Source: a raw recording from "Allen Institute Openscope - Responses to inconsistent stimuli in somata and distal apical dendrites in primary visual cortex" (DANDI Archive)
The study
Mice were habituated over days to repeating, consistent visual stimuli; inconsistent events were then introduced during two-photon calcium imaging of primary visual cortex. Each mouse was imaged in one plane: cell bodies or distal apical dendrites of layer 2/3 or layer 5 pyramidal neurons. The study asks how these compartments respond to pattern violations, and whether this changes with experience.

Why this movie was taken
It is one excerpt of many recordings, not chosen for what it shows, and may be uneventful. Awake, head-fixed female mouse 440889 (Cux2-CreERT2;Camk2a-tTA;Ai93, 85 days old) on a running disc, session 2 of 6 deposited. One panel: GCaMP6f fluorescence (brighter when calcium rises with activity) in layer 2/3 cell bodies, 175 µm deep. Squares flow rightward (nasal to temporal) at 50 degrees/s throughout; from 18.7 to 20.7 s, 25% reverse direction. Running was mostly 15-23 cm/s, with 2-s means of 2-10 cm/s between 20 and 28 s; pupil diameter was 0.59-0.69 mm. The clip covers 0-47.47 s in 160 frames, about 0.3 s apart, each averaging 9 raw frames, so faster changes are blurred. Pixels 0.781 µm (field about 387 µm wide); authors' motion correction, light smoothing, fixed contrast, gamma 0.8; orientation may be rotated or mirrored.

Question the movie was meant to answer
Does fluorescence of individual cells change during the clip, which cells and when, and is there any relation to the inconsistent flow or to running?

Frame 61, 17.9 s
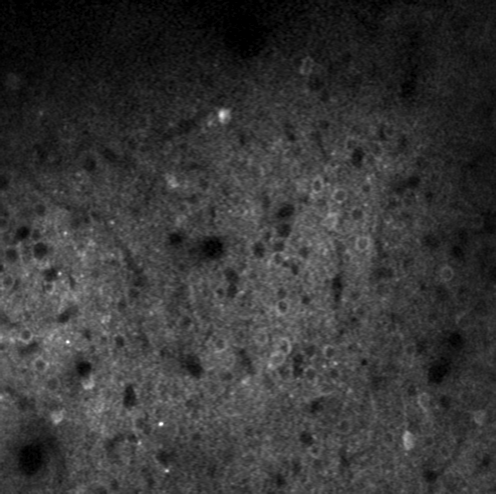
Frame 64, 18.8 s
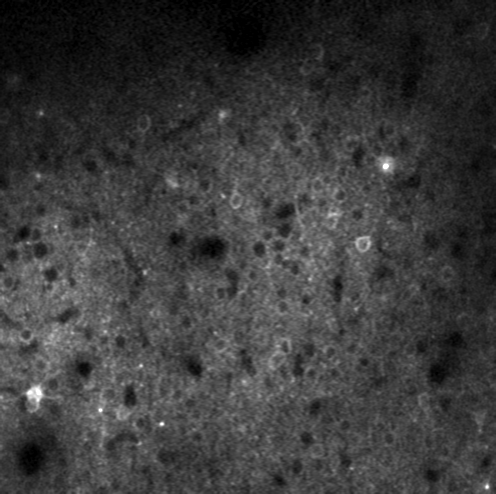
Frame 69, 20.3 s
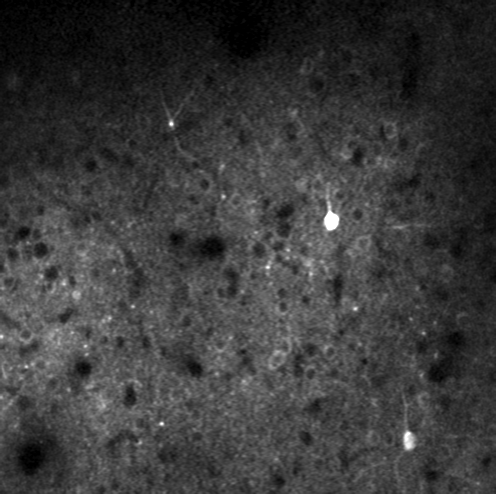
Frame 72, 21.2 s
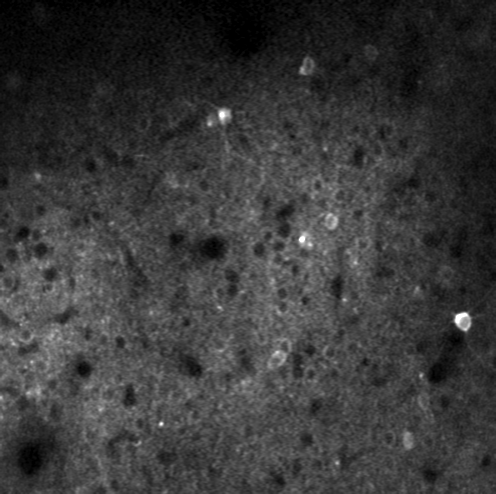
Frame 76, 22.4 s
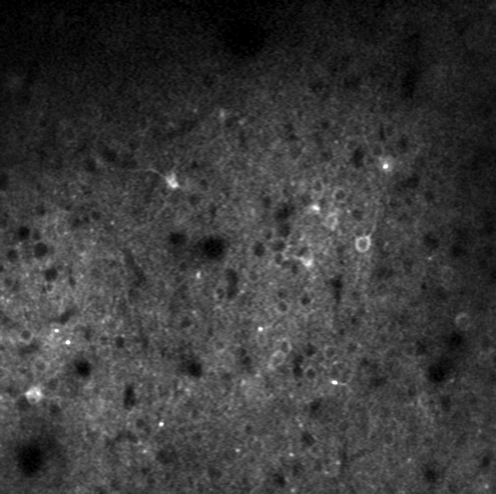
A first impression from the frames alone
Population recruitment within about a frame of the flow reversal, lasting until flow is restored. Seen: about two distinct sources were lit at 17.9-18.5 s, about nine at 18.8 s, and roughly 6-11 per frame until about 20.9 s, against a usual three; different cells and dendrites took part early and late. No other 2-s stretch away from the reversal matched this. Established: V1 responds to perturbed visual flow. Inference: a violation or reversed-direction response is plausible, because mean running had not slowed at 18.8 s. Limits: it is one event, two sources rose before 18.7 s, and slowing and pupil change overlap the second half.

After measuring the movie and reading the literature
Visual cortex cells respond when some squares reverse
In one of one reversals filmed in this clip, more nerve cells and cell branches than usual (roughly 1.4 to 2.2 times, depending on how they are counted) lit up in a mouse's visual cortex for about two seconds while a quarter of the drifting squares ran backwards, matching an average response the recording team has already published.

The test that would settle this, averaging every reversal of the session against running, pupil and eye position, cannot be run on a 47-s excerpt holding one event. What follows describes one event.

Layer 2/3 of this visual cortex is sparsely active: a median of nine detected sources is lit per frame. At the first frame after a quarter of the squares reversed, the number rose from 3 to 16, later to 31, stayed at 16 or more until 20.9 s, and was 5 at 21.5 s. Background outside the sources brightened by 3.7%. Because sources picked from the clip flatter any burst in it, I chose them again without the frames being tested: the reversal ranked first of 51 windows, at 15.1 against a median of 8.4. A different held-out scoring gave a smaller effect, 13.4 against 9.8. The rise is real, but its size depends on the counting.

Several results cut against the first reader. A second burst at 23.0 s, under normal flow, had the highest single-frame peak count and nearly equalled the reversal in one held-out test (13.0), though not in the other (11.9). Early and late participants overlap no less than elsewhere. Two sources rose one frame before the stated onset.

Raw-data handling could not easily have made the burst: averaging nine raw frames blurs timing by about 0.3 s but does not add active cells, fixed contrast clips only the brightest, and shift was at most 0.3 px. The excerpt contains the event, so it cannot show how typical it is.

The best explanation, at about 75%, is a visual response to counter-flow. Running had not slowed on average when it began. An arousal or slowing-related event keeps about 20%, because slowing and dilation overlap the second half and the 23 s burst. The other flow movies give little help: 3 of 3 positive, 0 of 3 significant alone, combined p 0.073, and one confounded by a run onset. Whether this is an error signal is untested: reversed squares also add a new direction and relative motion.

The response is already published. The group's analysis paper reports that layer 2/3 cell bodies respond significantly more to counter-flow onset than to uniform flow, and the data descriptor describes example traces, including this flow direction. Stronger responses to perturbed flow during running, explained by feature selectivity, are also known. Only the 23 s burst is left unexplained, and a single occurrence cannot interpret it.

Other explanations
1. Spontaneous, arousal or slowing-related event coinciding by chance, about 20%. For: running fell from a 19 to a 6 cm/s mean and pupil rose from 0.59 to 0.63 mm by the 20-22 s bin; the 23.0 s burst came at 2 cm/s with a dilated pupil. Against: the rise began while mean speed was 19 cm/s; the later slowing near 30 s (17 to 8 cm/s) brought no comparable burst (8-12 active); outside the event, activity did not correlate with running (rho -0.21, p 0.35) or pupil (rho -0.13, p 0.58), though 2-s bins and 22 points make this weak. Slowing and dilation may themselves follow the stimulus.
2. Eye movement or blink at the event: not testable, no pupil position supplied; about 5%.
3. Motion, focus or display artefact: under 1%. A depth shift too small to change structure is not strictly excluded.
4. Within the stimulus explanation, violation versus direction or relative-motion drive: not separable; needs habituated counter-flow or a direction-tuning block.

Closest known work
Nearest: PMC10860604 (opened in part), same dataset, stimulus, layer and compartment; reports the averaged L2/3 counter-flow onset response. It differs only in averaging over events and ROIs, so nothing about the main response is left as new; the unexplained remainder is the single 23 s burst. PMC10192216 (opened in part): same dataset, example traces. PMC8655498 (opened in part): V1 units respond to sudden stops of drifting gratings, more during running, explained by feature selectivity; differs in stimulus and in using silicon probes. PMC10632662 and PMC10950248: listings only, not opened; flow-perturbation responses and a model of them.

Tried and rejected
Image shift, focus change and repeated frames as causes. Fragmentation of cells into many sources: merging to 252 leaves the burst. Selection bias in ROI choice: real, shrinks the effect, does not remove it. Running or pupil as general drivers (no correlation, weak test). Early and late groups as unusually distinct (overlap ordinary). Slowing control in the Gabor movie of mouse 408021: no clean jump as running stopped at 8-11 s, but variable, so inconclusive. One script returned no output and was rerun with fewer windows.

